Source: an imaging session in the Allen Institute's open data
# A few loud synapses and a lull: the input to a neuron in mouse visual cortex

A screen full of moving stripes is a standard way to drive visual cortex. From the dendrites of the neuron described here, it looked like a modest event. Glutamate was already arriving steadily while the screen was blank, and the stripes raised the rate of detected release by only about 14%. Ten of 213 synaptic sites supplied about nine tenths of that net gain. Among the others, increases and decreases cancelled.

The most widely shared response came when the stripes disappeared. Release then fell below its resting level, on nearly every branch, for a few tenths of a second. One short stretch of one dendrite did the opposite: three neighbouring synapses there announced that the stimulus had ended.

## The neuron and the experiment

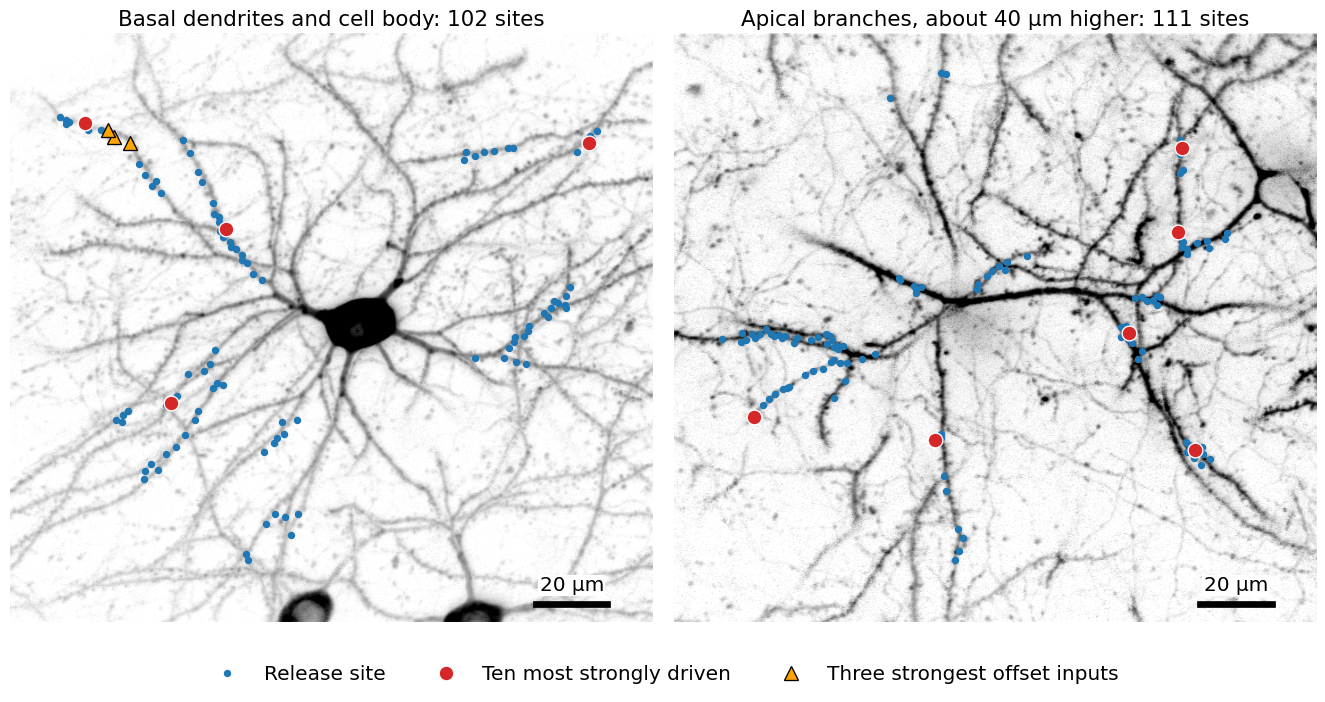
A cortical pyramidal neuron collects thousands of excitatory synapses. Basal dendrites spread around its cell body, and an apical tree rises towards the brain surface. In the upper layers of visual cortex, these dendrites receive axons from neighbouring pyramidal cells, from layer 4, from the thalamus and from other cortical areas. Each synapse carries a message from one sending cell, so watching many at once shows what the receiving neuron has to work with.

This neuron carried iGluSnFR4f, a membrane protein that brightens when it binds glutamate. Earlier work showed that the sensor can detect release at single synapses in living mice (Nature Methods, 2025; PMC12904790). A fast two-photon microscope, SLAP2, followed 102 release sites on basal dendrites and 111 on apical branches about 40 µm higher. The cell's shape suggests a layer 2/3 pyramidal neuron, although its depth is not documented. Fifteen of the upper sites, including the strongest of all, appear to lie on a neighbouring cell's branches (upper right). The totals below include them, and the main results hold without them.

The mouse, a 16-week-old male, was head-fixed and had no task. For about 24 minutes it saw full-field gratings drifting in eight directions, with two stripe cycles passing per second. Each grating lasted two seconds and was followed by a second of blank screen, presumably grey. Every direction, and a blank, was recorded 46 times in both planes.

Two measures appear below. An "event" is a flash of glutamate that rises well above the noise; large ones lasted about 35 ms at half height. Small releases are missed and some noise may be counted, so event rates are approximate. The "signal" is a site's average brightness relative to the grey screen. Neither reveals how strongly the synapse depolarises the cell. The cell body gave no usable calcium signal, so this is an account of input alone.

## 1. A few synapses supply almost all the net gain

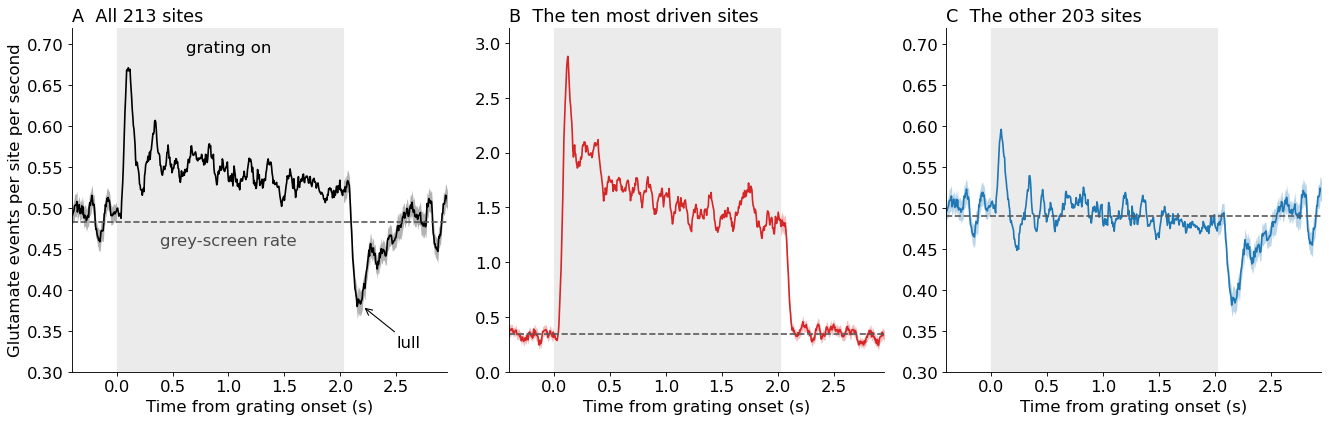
On a grey screen the average site produced 0.48 events per second. During gratings it produced 0.55, a rise of 14% (95% interval, 10 to 18%). That figure depends on what is counted: about 7% with fainter events included, 25% for the largest alone, and 1% in average brightness. The rise was front-loaded (panel A). Glutamate reached half its peak 65 ms after the grating appeared and peaked at 95 ms. The event rate was 32% above rest in that opening volley and only 7% above rest by the end of the grating.

The ten most driven sites, picked on half the trials and measured on the other half, went from 0.34 to 1.62 events per second (panel B). The remaining 203 went from 0.49 to 0.50 (panel C). The ten were no busier than average at rest, and even during gratings they carried only one event in seven. They were scattered across both planes, and two lay on the neighbouring cell. The basal tree showed the same pattern by itself: a 13% rise, with five of its 102 sites supplying 96% of it.

The flat average of the others hides real responses. Their small gains and losses repeated from one half of the trials to the other (correlation 0.67). Across all sites, 34 reliably gained events and nine reliably lost them. Those losses, with many fainter ones, erased a third to a half of the gains. Counting gains alone, the top ten supplied 46%. Gratings thus shifted release between senders as well as adding to the total.

Inhibition in the surrounding network is one possible reason. Large gratings are known to recruit somatostatin interneurons, which suppress layer 2/3 pyramidal cells (Adesnik and colleagues, 2012; reviewed in PMC3650670). If many of this neuron's senders are such pyramidal cells, only those well matched to the grating would break through, while others would fall below their resting rate. Inhibition was not measured here, and stripes of another size or speed might have given a larger net gain.

## 2. When the grating ends, the input briefly falls below rest

Between 100 and 300 ms after a grating vanished, release dropped to 0.42 events per second. That is 14% below the grey-screen rate (interval, 7 to 20%). The signal fell by about 2%. It was lowest at about 150 ms, had half recovered by 290 ms and was nearly back by half a second.

Unlike the excitation, the lull was widely shared. The signal fell below its pre-grating level at 79% of sites, reliably so at 107, and on 20 of the 21 stretches of dendrite. Blank trials drifted downward too, at 63% of sites, but had no comparable notch. The lull reached even the 97 sites with no detectable sustained response or direction preference. The event rate dropped by 17% in the apical plane and 9% in the basal plane. One direction, 0°, was followed by no net lull.

Brain movement is an unlikely cause, and the brightness of the cell body showed no matching dip. The lull deepened to 24% in the stillest half of the trials. In the restless half, release still dipped, but only to about 5% below rest, which is within the noise.

Exhausted synapses also fit poorly. If terminals had run short of vesicles, those driven hardest should have dipped most. Instead, the ten loudest showed no lull (panel B). Tuned sites typically dipped about 1% after their preferred direction and 2 to 3% after the perpendicular ones, though lingering glutamate could mask part of a dip. A better guess is that inhibition outlasts the visual drive, or is triggered afresh by the change on the screen. For a moment the senders would then have lost their excitation while still being held down.

## 3. Three neighbouring synapses signal the ending

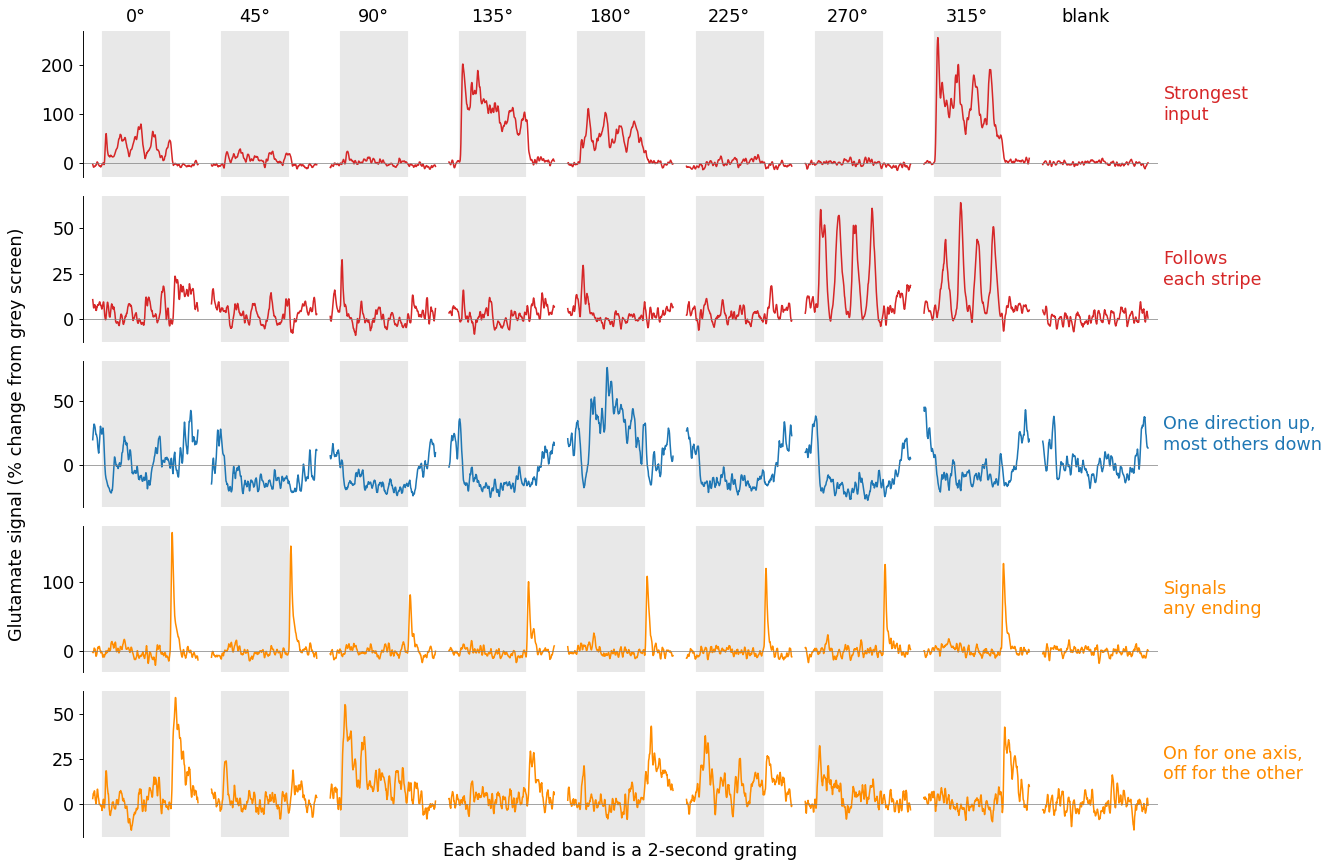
Seven sites released reliably more glutamate just after a grating than either before it or late in it. The clearest is in the fourth row of the figure. This synapse ignored the appearance of the stripes and their two seconds of motion. About 90 ms after they vanished, it gave a pulse that peaked roughly 135% above its resting signal and lasted 75 ms. It did so for all eight directions. The pulse was detectable after 59% of individual gratings, against 7% of blanks.

The three strongest offset inputs all lay within about 7 µm of one another, on one basal branch some 85 µm from the cell body (triangles in the first figure). Three sites picked at random would share a stretch of dendrite about 1% of the time. They do not seem to be one bright synapse seen three times, because their trial-to-trial fluctuations were almost independent (correlations of 0.08 to 0.13). The second peaked at only 40%, but had the same fast timing as the first and might share its axon.

The third had slower timing and a different message (bottom row). It responded during gratings drifting at 90°, by 18% on average, but gave only 7% when they ended. Its offset response was about 40% after the perpendicular 0° grating, and roughly 20 to 30% after 180° and three of the oblique directions. Its sender might be rebounding from inhibition, although its average release was not suppressed during those gratings. Rebound firing after imposed inhibition is documented in the visual cortex of anaesthetised mice (Shapiro and colleagues, 2025; PMC12369306).

This branch therefore receives a pulse, mostly through one synapse, just as input elsewhere dips. It could act as a local detector of stimulus endings. That is a guess based on one cluster, noticed after the fact, with no measurement of the branch's voltage.

## 4. Half the inputs are tuned, most of them faintly

The signal depended on drift direction at 108 of the 213 sites, 42 basal and 66 apical, or at 91 after discounting fluctuations shared across the image. Preferences were fairly stable, with a median correlation of 0.70 between the first and second halves of the session. Strength varied enormously. The typical tuned site brightened by 4.5% for its preferred direction, while the strongest, on the neighbouring cell, brightened by 121% (top row). Direction explained about 9% of the trial-to-trial variation at a typical tuned site, and more than 30% at only ten.

Some senders also reported where the stripes were. At 87 sites the signal rose and fell with the two cycles per second, and 31 of those had no detectable direction preference in their average signal. Deep modulation was rare, however. Of the 30 sites whose preferred response exceeded 10%, only one or two had a rhythmic component larger than the steady one. The second row shows the clearest, with four clean pulses for four passing stripes. This is the behaviour of a classical simple cell, whose receptive field has separate light and dark zones. Eye movements may have blurred the rhythm at other sites.

The middle row shows a sender that signals in both directions from its resting level. Its signal rose by 31% for motion at 180° and fell by 9 to 16% for six other directions. A synapse that is active at rest can inform the neuron by falling silent.

These differences probably reflect the variety of the sending cells. Superficial neurons are known to respond to gratings less often and less strongly than those nearer layer 4 (eNeuro, 2020; PMC7092962). The loud inputs could come from deeper cells, but release probability and sharpness of focus also affect how loud a site appears.

## 5. Both trees favour the same axis of motion

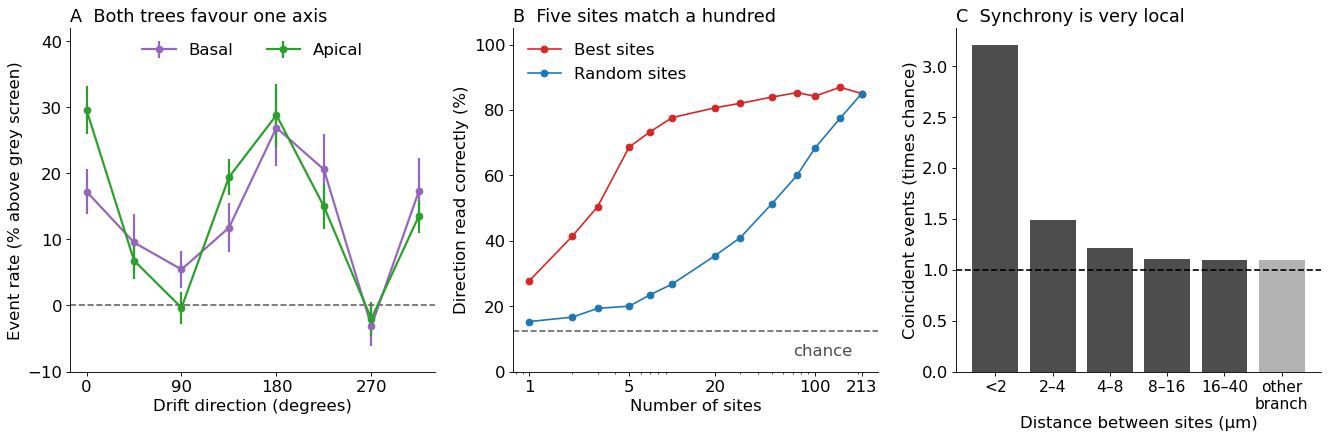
The 14% average gain conceals a strong preference (panel A). Gratings moving along the 0°–180° axis raised total release by 26%. Gratings moving along the perpendicular axis changed it by nothing measurable, within about 5% either way. For those gratings, a screen full of moving stripes delivered as many events as a blank one, from a different mix of synapses.

Of the 108 tuned sites, 53 preferred a direction on the favoured axis and ten preferred one on the perpendicular axis. An even spread would give 27 each. The imbalance remained, at 39 to eight, when close neighbours were counted only once. Basal and apical inputs favoured axes about ten degrees apart, well within their uncertainty, and 17 of the 21 stretches of dendrite leaned the same way.

Here the quiet majority matters. The 203 sites outside the top ten gained 12% for the favoured axis and lost 7% for the perpendicular one. Their contribution cancels across directions, yet it adds to the contrast between directions.

One explanation is selective wiring, since similarly tuned neurons in mouse visual cortex are more likely to connect (see PMC10054929). A bias spread over many branches would also fit the finding that orientation tuning survives removal of the apical tuft (Nature Communications, 2019; PMC6879601). Alternatively, the neuron may be sampling a biased neighbourhood. The known excess of cells preferring horizontal and vertical (see PMC9588922) would not by itself suffice, since the best and worst axes here are both of that kind. The neuron's own spikes may favour the same axis as its inputs, but that remains a prediction.

## 6. Five good synapses say as much as a hundred random ones

A weighted sum of all 213 signals identified which of the eight directions was shown on 85% of held-out trials, where chance is 12.5% (panel B). The five best sites achieved 69%, matching the 68% of a hundred random sites. The ten best reached 78%. The information was concentrated but also redundant, because the sites left after removing those ten still gave 63%.

Basal sites alone gave 63% and apical sites 73%, or 67% without the neighbouring cell. Weights learned in one half of the session still gave 73 to 77% in the other half. In contrast, the plain average of all sites gave only 17%. On a single trial, the identity of the active synapses says far more than the total amount of glutamate.

The axis of the stripes was available before their direction of travel. The first 150 ms of input identified the axis on 72% of trials, against a chance level of 25%. When the axis was right, the choice between its two directions was correct only 58% of the time, rising to 91% with the full two seconds. This order makes physical sense, since orientation is present in the first frame while motion has to unfold. All these figures describe information arriving at the dendrites, which the neuron need not use in the same way.

## 7. Neighbouring synapses are mostly independent

Sites less than 2 µm apart had events within 15 ms of each other 3.2 times as often as the stimulus alone would predict (panel C). The ratio fell to 1.5 at 2–4 µm and 1.2 at 4–8 µm. Beyond that it was 1.1, the same as for sites on different branches.

Similarity of tuning faded just as fast. Tuning curves correlated at 0.33 within 2 µm and 0.18 at 2–4 µm. Farther along the same branch the figure was 0.11, indistinguishable from the 0.10 of randomly placed sites. At the shortest distances, overlapping light or spreading glutamate could produce the whole effect. These dendrites thus show no convincing patches of shared direction preference, which makes the offset cluster more of an exception.

A few distant pairs were closely linked. Two basal sites on different branches, 57 µm apart, had 85 coincident events where seven were expected, and their tuning curves correlated at 0.91. Two apical sites 93 µm apart had 93 where 11 were expected. Both links persisted when the brain was still. These were the most extreme of about 22,000 distant pairs. Each may be one axon contacting the neuron twice, or two senders that fire together. Only about 15% of one site's events were matched at its partner, as might be expected if each terminal releases unreliably.

## How far the picture extends

These results come from one session in one mouse and from a small share of one neuron's synapses. Sites were found through their activity, so nearly silent synapses are under-represented. Running and pupil size were not available, and brain movement is only a rough guide to the animal's state. The net gain was about 10% in stiller trials and 17% in restless ones, and it fell from 17% to 10% between the two halves of the session; neither difference is secure. The favoured axis was present in all these subsets. Leaving out the neighbouring cell's branches gave a net gain of 10%, a gain of 23% on the favoured axis and a lull of 13%.

The session gives little support to a sharp division of labour between basal and nearby apical dendrites. The basal opening volley peaked earlier, at 90 ms against 135 ms, and was about twice as large. Yet three sites supplied more than half of it in each plane, and the difference in size was within what chance sampling of sites could give. The larger differences lay between individual synapses, often on the same branch. Whether this neuron's spikes follow its few loud inputs or the slight shared bias of its many quiet ones is the main question left open.

